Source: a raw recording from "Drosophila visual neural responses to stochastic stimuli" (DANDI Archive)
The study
The authors altered ion channel expression in single cell types of the fly motion-detection circuit and asked how input timing relates to the speed tuning of the direction-selective T4 (light edges) and T5 (dark edges) cells. Mi1 is one of the excitatory inputs to T4.

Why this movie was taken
It is one of many recordings, here from a female labelled as a genetic control (Mi1 driver, no manipulation), for comparison with manipulated flies. The optic lobe of a living fly was imaged by two-photon microscopy (930 nm); T4 and T5 express GCaMP6f, brighter when calcium rises. Left: fluorescence, fixed contrast. Right: dF/F against each pixel's 25th percentile in this clip, black -40.9%, white +521.8%; dim pixels damped. The clip is the first 780 of 12762 raw frames, 4 averaged per frame, about 0.31 s apart, 0 to 59.69 s, assuming 13 Hz (the series header says 3 Hz). Visual stimuli were used, but what was shown, and when, is not stored. Scale and orientation are unknown. Stripes or uniform flicker are probably stray stimulus light; black margins and jumps can come from motion correction. No structures are labelled.

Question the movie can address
Does calcium in T4 and T5 change during this minute, and if so where and when?

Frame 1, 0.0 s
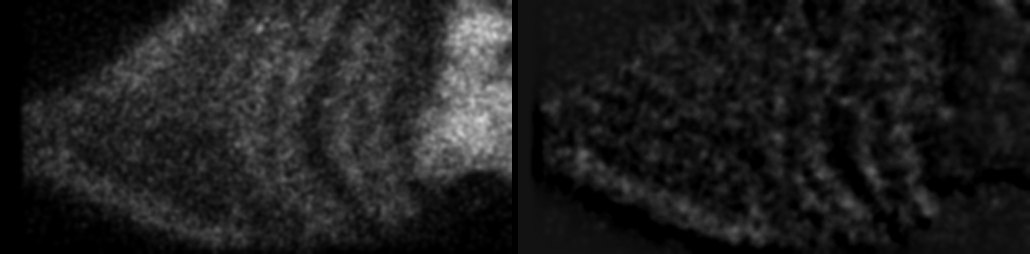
T4 and T5 neurons compute the local direction of visual motion. In other work, T4 dendrites in medulla layer 10 combine fast excitation from Mi1 and Tm3 with differently timed inputs from Mi9, Mi4, C3 and CT1, so only one direction of light-edge motion drives them strongly. T5 does the equivalent for dark edges in the first lobula layer, using Tm inputs. Both send axons to the lobula plate, where four layers receive terminals tuned to four directions [PMC5582866]. Depolarization opens voltage-gated calcium channels, and GCaMP6f reports the calcium that enters. The study asks whether the timing of inputs such as Mi1 sets speed tuning; this control fly has unaltered Mi1 and should show the normal circuit.

The four curved bands are probably the lobula plate layers. The much brighter, lumpy mass beside them is probably T4/T5 cell bodies, which lie in the cortex covering the lobula plate [PMC6797552]; its brightness alone does not mean high calcium. On the other side of the bands, two labelled strips converge around a dimmer triangle. That layout fits the two dendritic layers, one belonging to T4 and the other to T5, with their axons crossing the chiasm between them.

The cells now appear near their resting calcium level: dF/F is low across the bands, strips and mass, and no layer stands out as active. The paired light and dark rims along tissue borders and bands most likely reflect slight tissue displacement, not calcium entry.

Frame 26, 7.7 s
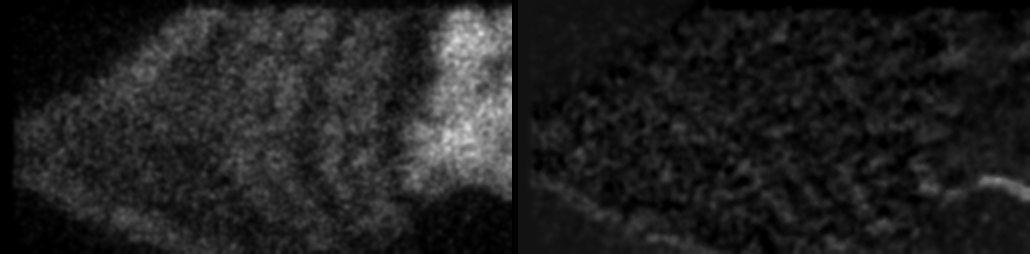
T4 and T5 stay close to their baseline calcium through these first 7.7 s. No band of the putative lobula plate brightens as a unit, and the bright mass keeps its level, so no terminal layer shows the coordinated calcium entry expected when many cells see motion in their preferred direction. Probably little effective motion is reaching this part of the visual field, and inputs such as Mi1 are not driving enough T4 depolarization to open many calcium channels. A steady low level of activity would be hidden, because dF/F is measured against each pixel's own baseline.

What does change is the brain's position. The neuropil and mass shift together, and a thin dF/F rim appears along the mass's lower border at 3.7 s, is gone by 5.2 s and returns more strongly at 7.7 s, when the bands also blur. Labelled tissue moving into previously dark space explains this better than calcium; muscle contractions in the living fly are a possible cause.

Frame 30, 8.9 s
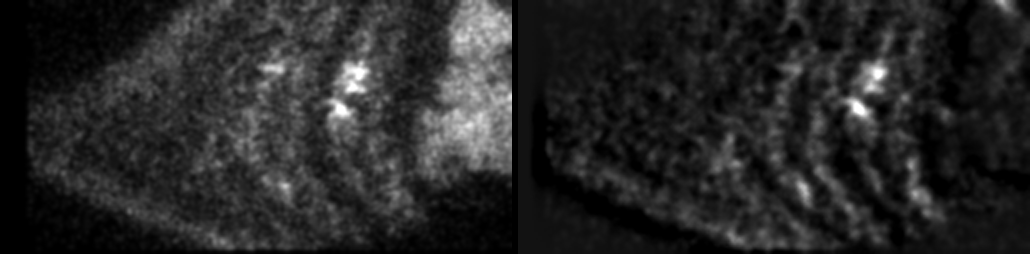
T4 and T5 terminals now take in calcium, the first clear activity of the clip. dF/F rises weakly along about four curved bands by 8.3 s. At 8.6 s two adjacent sites in one band, the second from the bright mass, flare, and they are brighter still at 8.9 s, when a smaller site appears in a band farther from the mass. The brain also shifts around 8.3 s, which may exaggerate the fainter stripes. The strongest sites, however, outshine their surroundings in raw fluorescence and keep rising while the tissue is nearly still, so they are calcium.

The four bands strengthen the lobula plate reading. Because terminals there are retinotopic, the compact hot spots probably belong to a few neighbouring columns that received strong preferred-direction input, while weaker signals in other bands suggest mixed directions or a change in light. T4 and T5 share these layers, so the edge polarity is unknown. The bright mass does not brighten in parallel.

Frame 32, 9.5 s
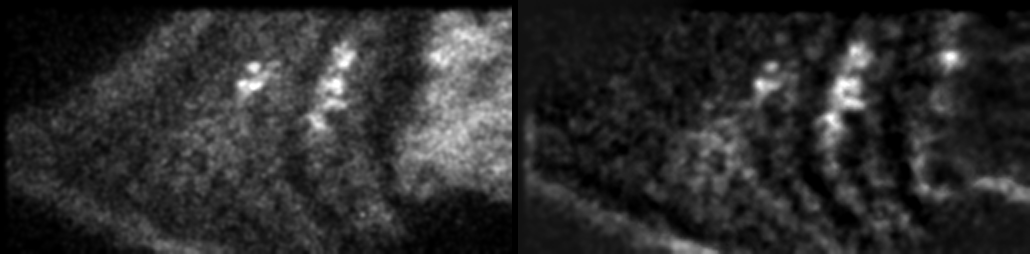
T4 and T5 terminals keep taking in calcium, and the response spreads from the first hot spots to neighbouring terminals. In the band second from the bright mass, a small site joins one end of the active group at 9.2 s and is strongly lit by 9.5 s, making a broken chain along the band. The weaker site in the band farther from the mass grows into a bright cluster. A faint site lower in the neuropil fades by 9.2 s. The strong sites keep their spacing as the brain jumps between 9.2 and 9.5 s, so these are the same terminals gaining calcium.

Retinotopy suggests that neighbouring columns are being recruited, perhaps as an edge or patch moves across their receptive fields. Activity in two bands at similar levels fits mixed motion directions in one region of visual space, though without the stimulus this is a guess. The new dF/F rims at the mass's border at 9.5 s come from the jump. The compact spot just inside the mass is different: with the shift discounted it has been brightening since 8.3 s while the rest of the mass stays flat, so one or a few cell bodies are probably filling with calcium too.

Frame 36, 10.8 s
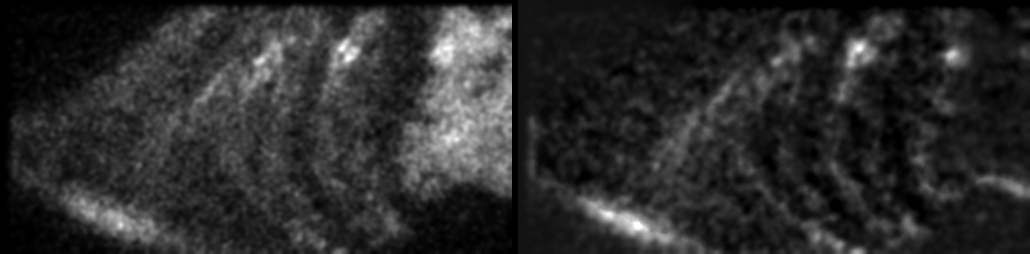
T4 and T5 terminals are now clearing calcium, and they do so in order along the retinotopic map. In the band second from the bright mass, the chain is still broadly lit at 9.8 s. It then dims from one end: those sites are faint by 10.5 s, while the opposite end stays strong, peaking around 10.5 s and still lit at 10.8 s. The cluster in the band farther out fades too, leaving weaker sites displaced toward the same end. This ordered loss suggests the effective stimulus is leaving some columns while still driving others. Once drive ends, pumps and exchangers probably restore calcium, and GCaMP6f follows within a few hundred milliseconds.

Meanwhile the cells light up upstream of these terminals. In the strip on the side of the lower band ends, probably a T4 or T5 dendritic layer, fluorescence more than doubles by 10.8 s, spreading along the strip toward the meeting point of the two strips. A thin process leading from the outermost band's cluster into the chiasm brightens with it from 10.2 s, as expected of axons carrying the response from dendrites to terminals. The other strip stays at rest, so one of the two cell types probably dominates. The spot in the mass stays lit through the shifts, which supports calcium in a cell body.

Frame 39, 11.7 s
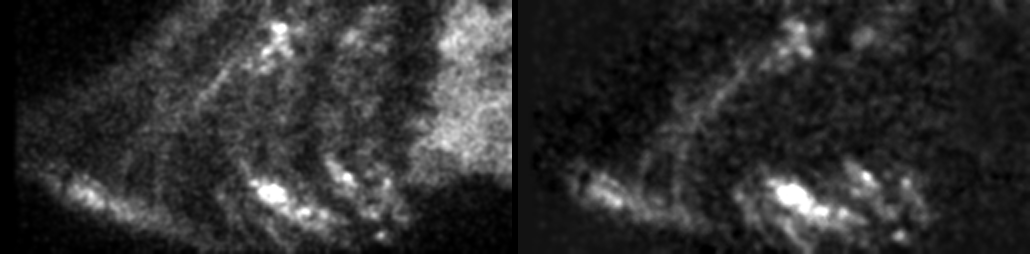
A second, separate group of T4 and T5 terminals now takes in calcium, at the opposite end of the curved bands. Two small sites appear there at 11.1 s. The larger, in the outermost band, becomes a patch by 11.4 s and the brightest cluster so far by 11.7 s, when sites in bands nearer the mass also flare. The brain has shifted and brought some of this region into view, but raw fluorescence rises well beyond its surroundings.

Meanwhile, the last strong site in the band second from the mass peaks near 11.1 s, then fades. The inactive stretch between argues against simple spread along neighbouring columns; probably a distant part of visual space is now stimulated. In the outermost band the first group stays active, its lit sites creeping toward the band end.

The lower strip is at its brightest around 11.1 to 11.4 s, and thin processes can be followed from it across the chiasm to the first group's outermost terminals. Dendrites, axons and terminals of the same population are therefore probably loaded with calcium together. The spot in the mass remains well above the cell bodies around it, though past its peak, so that signal is slower than those in the terminals.

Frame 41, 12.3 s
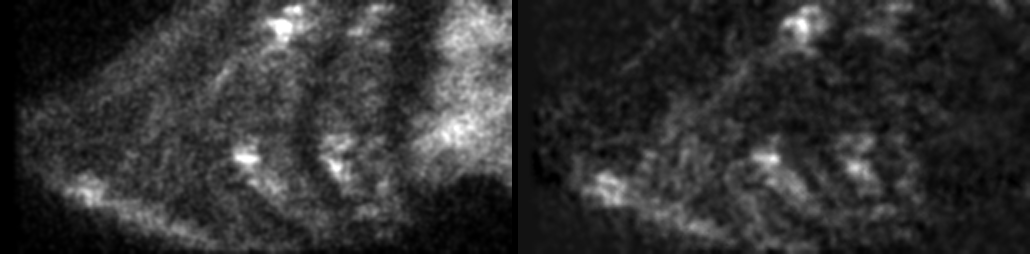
T4 and T5 terminals in the second group pass activity along the bands, from the end where it began toward the first group. In the outermost band, the trailing sites fade by 12.0 s, the dominant cluster weakens, and a neighbouring site toward the middle brightens; by 12.3 s that site is the strongest there. In the band second from the mass, the active site is bright at 12.0 s and dimmer at 12.3 s, with a faint response ahead of it. The tissue shifts slightly, but not enough to explain leading terminals gaining calcium as trailing ones lose it.

This sequence fits a moving edge or patch driving successive retinotopic columns while extrusion clears calcium behind it. The first group's outer-band cluster stays lit, so two separate regions remain active.

The lower strip keeps its calcium at 12.3 s, nearly as bright as at 11.4 s. Its apparent loss at 12.0 s is not a biological pause, because at that moment the whole chiasm side, including the silent strip, is darkened by the motion correction.

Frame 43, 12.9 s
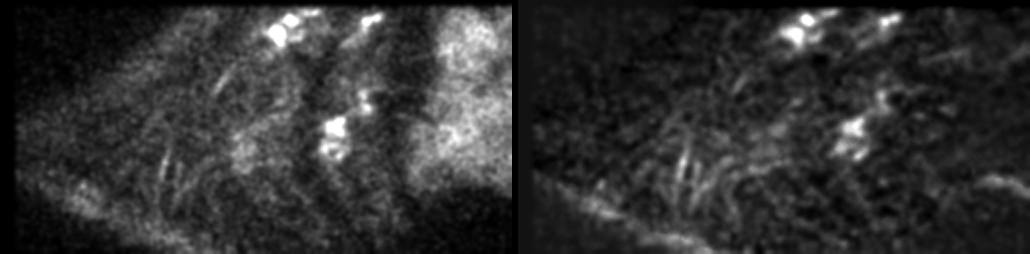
T4 and T5 terminals in the second group now respond differently by layer. In the band second from the mass, calcium keeps advancing toward the first group: the trailing site fades by 12.6 s as terminals ahead of it brighten, and by 12.9 s these form a strong cluster with a smaller active site farther along. The brain has shifted slightly the opposite way, so displacement cannot produce this advance. In the outermost band, the leading site dims at 12.6 s and is nearly gone by 12.9 s, so its columns have probably lost preferred-direction drive while the other layer's tuning is still matched.

The first group also moves on. Its outer-band cluster stays intense, and in the band second from the mass the sites that light up by 12.6 s lie closer to the band end than those active before. This looks less like the same terminals being driven again than like a feature reaching the next columns.

Thin, paired processes in the chiasm have brightened steadily since 12.0 s and peak at 12.9 s. They are probably T4/T5 axons filling with calcium, a rise too gradual for branches simply jumping into focus. The lower strip is now dimming. The rim on the mass's border returns with the shift, again favouring displacement.

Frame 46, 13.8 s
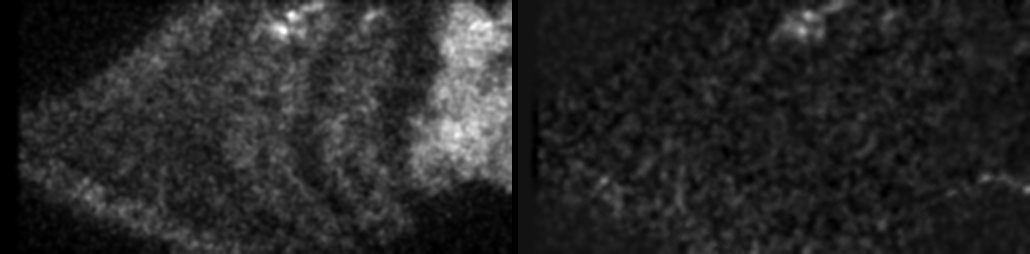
T4 and T5 terminals are returning toward resting calcium almost everywhere, and this time calcium does not move on to the next columns. In the band second from the mass, the second group's strong cluster and the smaller site ahead of it dim together by 13.2 s and are near baseline by 13.5 s. The first group's sites at the end of that band also fade. Only its cluster in the outermost band lasts, strong at 13.2 s and weaker by 13.8 s.

This shared decline differs from the earlier sequential handoffs. Preferred-direction drive probably ended across much of this view at once, perhaps because the motion paused or ended, leaving pumps and exchangers to clear calcium. The surviving cluster may have held more calcium or been driven longer.

The paired processes in the chiasm fall back over about a second, in step with the lower strip, which fits axons and dendrites losing calcium together. The bright mass changes little, so tissue brightness has not fallen generally.

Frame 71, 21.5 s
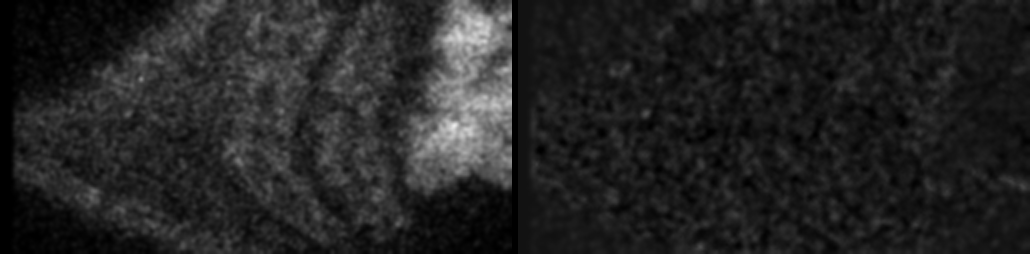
T4 and T5 terminals finish clearing calcium and then stay near rest. The last active cluster, in the band farther from the mass, is at background by 15.1 s, so its calcium did not outlast the bout by much more than a second. The sampled moments from then to 21.5 s show no strong site in any band, only a faint brightening near that cluster's old position at 19.1 s, too weak to count securely as a response.

The bands and the bright mass remain visible at similar brightness, so loss of focus is unlikely to explain the quiet. Activity therefore came as a bout of about 6 s between two quiet periods. This fits a motion stimulus followed by a static or blank interval, though the stimulus timing is unknown. In other work, T4 and T5 respond little without motion, partly because they need well-timed inputs to reach strong depolarization.

The mass's border streak still comes and goes while the terminals are silent, further favouring displacement.

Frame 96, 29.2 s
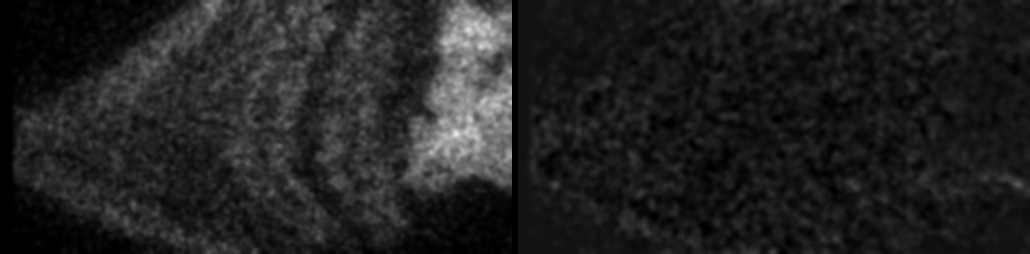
T4 and T5 terminals respond in one ordered sweep, then return to rest. Small sites ignite at the lower ends of two bands at 23.1 s. In the outermost band they become an intense beaded row by 23.7 s, and the lit stretch then moves away from the lower ends, reaching the middle of the bands by 24.6 s. The band second from the mass follows the same path more weakly, and the last faint sites lie nearer the opposite ends of the near bands at 25.5 s. The brain moves little at first and raw fluorescence far exceeds neighbouring tissue, so this is calcium. The path and the dominant layer repeat the second group's advance at 11 to 13 s, which fits a feature crossing retinotopic columns in the same direction.

What differs is upstream. The lower strip, so bright in the first bout, stays at rest, while the other strip brightens modestly from 24.3 to 25.8 s. If the strips are the T4 and T5 dendritic layers, the two sweeps were probably carried by different cell types and so by opposite edge polarities; the modest rise leaves some room for a focus change. From 26.8 to 29.2 s no strong site appears, consistent with completed calcium clearance and little effective motion drive.

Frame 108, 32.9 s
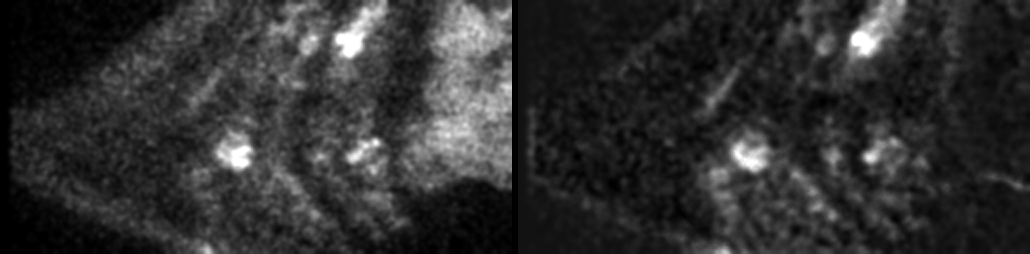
T4 and T5 terminals begin another strong bout of calcium entry, after staying near rest until 31.7 s. At 32.3 s calcium rises weakly along several bands at once, only in the half toward the mass's lower border. By 32.9 s compact clusters flare midway along a band near the mass and one farther out, at the edge of that weakly active stretch, and a third lights up at the opposite end of the bands. Raw fluorescence rises with dF/F, so these are calcium.

The weak multi-layer rise is probably a poorly direction-selective response to new contrast or motion onset, and the clusters columns given strong preferred-direction drive. The same order occurred at 8.3 to 8.9 s, so those faint stripes were probably calcium too, and related stimuli may begin about 24 s apart. Unlike at that onset, distant regions are active together.

A thin process in the chiasm also brightens at 32.9 s. The mass keeps its brightness and other structures stay sharp, so this is probably calcium in an axon serving the active terminals near the upper band ends.

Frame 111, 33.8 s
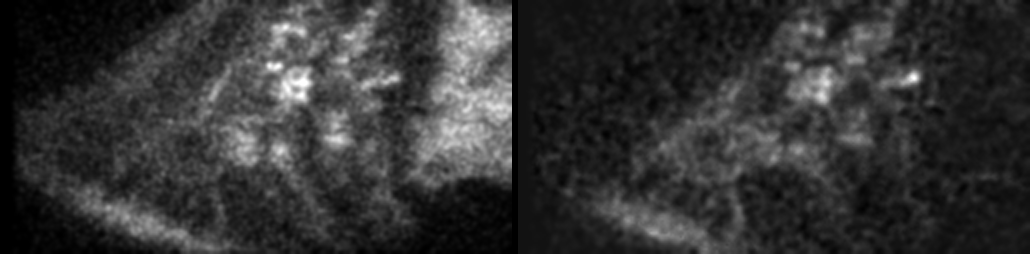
T4 and T5 terminals are passing activity to new sites as the first clusters of this bout clear calcium. The cluster near the mass fades by 33.2 s, and a weaker site lights up closer to the middle of the bands by 33.5 s. At the opposite end, the strongest cluster dims after 33.2 s, while a spot in a band farther from the mass, nearer the middle, grows into a broad cluster by 33.5 s. These changes occur with little tissue movement, so they are calcium.

The turnover within about 0.6 s fits motion driving successive columns, with different layers reporting different directions, though the stimulus path is unknown. Thin processes in the chiasm brighten and a second segment appears at 33.5 s; because the tissue is steady, axons filling with calcium is the better reading.

At 33.8 s the lower strip joins in, its fluorescence doubling within a fraction of a second while the other strip stays at rest. The brain shifts slightly at the same time, but the mass holds its brightness, so dendrites taking in calcium explains this better than focus. A new site beside the mass has been rising since 33.2 s and is now strong. It lies where fibres link the cell bodies to the bands, so it may be a terminal in the nearest layer or a neurite.

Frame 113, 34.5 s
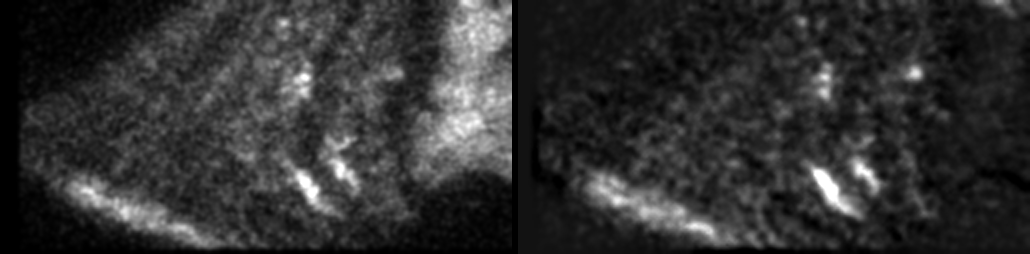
T4 and T5 terminals toward the band ends, by the mass's lower border, now take in calcium strongly while sites nearer the middle clear it. In the second-outermost band, a narrow streak flares at 34.2 s, then brightens and lengthens toward the band end by 34.5 s. In the next band nearer the mass, calcium shifts the same way: the site lit at 34.2 s fades as one nearer the end brightens. The brain moves far less than these sites do, and raw fluorescence rises, so this is calcium entry.

Parallel advance in two layers fits one moving feature crossing successive columns. It runs opposite to the sweeps at 11 to 13 s and 23 to 25 s, and it leads in the second-outermost band, which answered those sweeps weakly while the outermost band led. In other work the two layers farthest from the cell bodies prefer front-to-back and back-to-front motion [PMC5582866], so these bands probably hold oppositely tuned terminals.

The lower strip now reaches its peak, about three times its resting fluorescence, which suggests that the dendrites of one cell type are strongly driven as the sweep passes. The site beside the mass stays strong before fading, supporting calcium there. The chiasm processes dim over about a second, as axons clearing calcium should.

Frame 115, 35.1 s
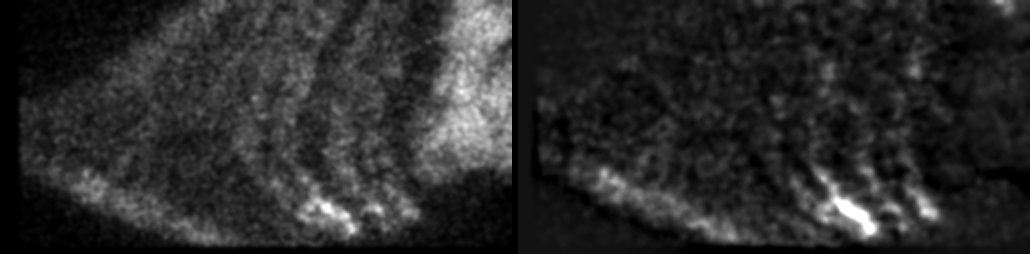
T4 and T5 terminals keep handing calcium on toward the band ends, and more layers join in. In the band farther from the mass, the streak extends endward by 34.8 s; by 35.1 s its first-lit part has dimmed while the end stays intense. The next band nearer the mass repeats this more weakly: its streak fades as a small site lights nearer the end. In the band closest to the mass, a cluster appears at 34.8 s and strengthens by 35.1 s, when a weak site also shows on the streak's outer side. The mid-band cluster and the site beside the mass decay meanwhile. The brain moves far less than the activity does.

A rise at one end with loss at the other favours a row of neighbouring terminals over one axon branch filling, and so a feature crossing retinotopic columns. Activity in three, perhaps four, layers at one place is hard to explain by a single direction; probably the feature carries several local directions, or strong contrast change weakly drives non-preferred cells.

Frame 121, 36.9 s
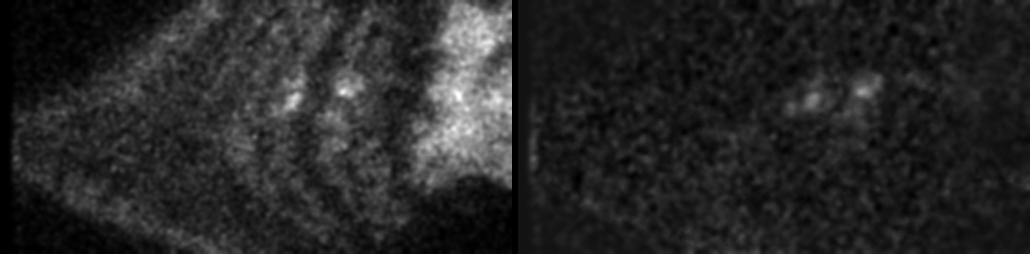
T4 and T5 terminals near the lower band ends clear their calcium, and then a new pair of sites fills near the middle of the bands. In raw fluorescence the intense streak dims by 35.4 s, while the cluster closest to the bright mass, among the last recruited, stays strong. Both are weak by 35.7 s, so most of the decline comes before the brain jumps at 36.0 s. With no site taking over, the feature has probably left the imaged columns, and pumps and exchangers restore resting calcium.

That jump removes some thin stripes along the bands. With the displacement discounted, though, all four bands still show a response near the lower ends at 35.4 s, so the multi-layer activity was real. The lower strip also loses its signal gradually, starting before the jump, as dendrites clearing calcium would.

After near-silence at 36.3 s, two bands lift faintly at 36.6 s, and compact clusters flare at neighbouring positions in both by 36.9 s. Raw fluorescence rises with little tissue movement, so this is calcium. A new feature has probably reached one patch of visual space, exciting cells with different preferred directions.

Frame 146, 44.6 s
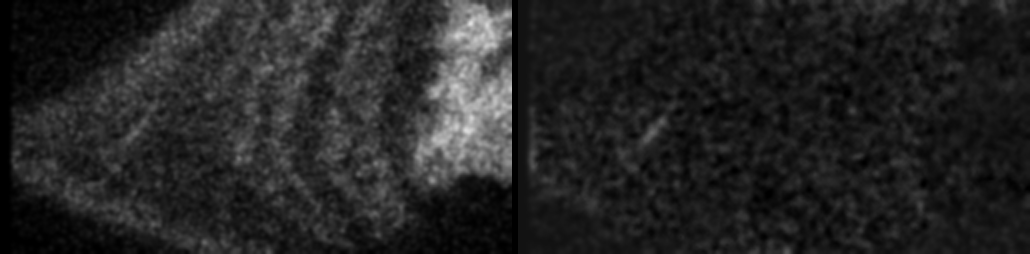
T4 and T5 terminals end this bout of activity and go back to rest. The paired clusters in two neighbouring bands stay lit at the same places, strongest near 37.5 s. The one nearer the bright mass fades first, and both are at background by about 38.8 s. The feature probably drove the same few columns throughout, then left, and extrusion cleared the calcium. This bout, starting near 32.3 s, lasted about 6 s, much like the first. That supports a recurring stimulus, though its timing is unknown. No band holds a strong site from then to 44.6 s, while the layers stay visible, so the terminals are quiet rather than out of focus.

One axon is not quiet. A thin process crossing the chiasm begins to brighten at 42.8 s, more than doubles its fluorescence by 43.4 s and fades over the next second or so, in the same place. The part of the lower strip near the meeting point of the strips rises weakly with it. The brain is nearly still and neighbouring structures do not change, so this is more likely a calcium transient in a few T4 or T5 cells than focus drift. Their terminals probably lie outside the imaged field, since no band answers.

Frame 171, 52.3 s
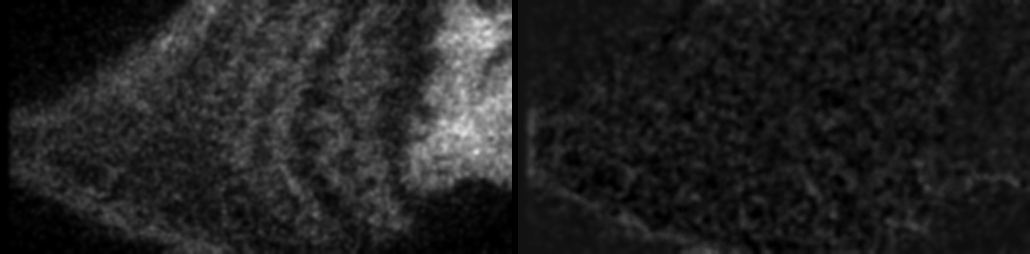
T4 and T5 terminals respond in another sweep, this time toward the lower band ends, then return to rest. Calcium first rises modestly near the upper end of the band second from the mass at 44.9 s, then at a site midway along the nearest band by 45.5 s. From 46.2 s strong sites appear midway in the second-outermost band and its neighbour nearer the mass, and both run as beaded rows to the lower ends by 47.4 s. The brain shifts, but raw fluorescence far exceeds neighbouring tissue, so this is calcium entry. A feature has probably crossed successive columns.

As the sweep ends, a few point-like sites light up near the middle of the bands from 47.1 to 48.0 s. Only faint remnants persist at 48.3 s, and no terminal stands out through 52.3 s, as drive ends and extrusion clears calcium.

This sweep repeats the direction and leading layer of the one at 34 to 35 s and reverses that of 23 to 25 s. Once more the strips differ: the lower one stays at rest, while the other rises slightly from 45.5 to 46.5 s. Sweeps have now crossed the lower ends near 11, 23, 35 and 47 s, about every 12 s, which suggests a regular stimulus sequence.

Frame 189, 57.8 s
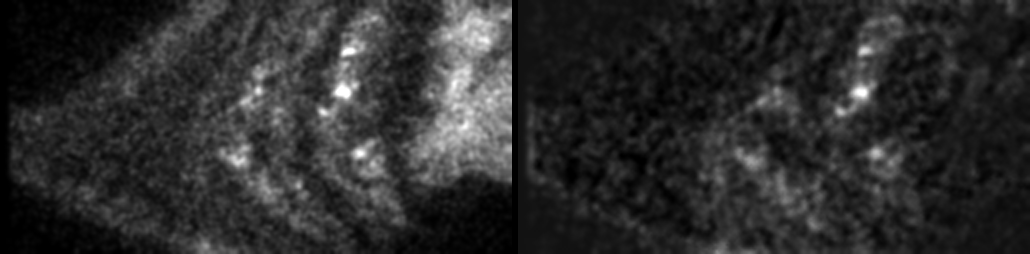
T4 and T5 terminals begin another bout after staying near rest through 56.3 s. At 56.6 s calcium enters sites near the lower band ends, in one band close to the bright mass and more weakly in the outermost one, and by 56.9 s both hold beaded rows. The lit stretch then moves away from the lower ends step by step. By 57.8 s the endmost terminals in both rows have dimmed, the sites nearest the middle remain lit, and new clusters flare beyond them, including an intense chain reaching toward the opposite end in the band second from the mass. Raw fluorescence rises far more than tissue movement could explain.

The parallel shift in two layers fits a feature crossing retinotopic columns, the reverse of 34 to 35 s and 46 to 47 s. The lower strip is still at rest, so dendritic calcium is not yet visible in this plane.

The onset comes about 24 s after the bout at 32.3 s, itself 24 s after the first, yet the middle bout ran the other way. The closest match is the first bout: the chain now lit occupies the sites that led at 8.6 to 9.5 s. That suggests a stimulus sequence whose full cycle is about 48 s.

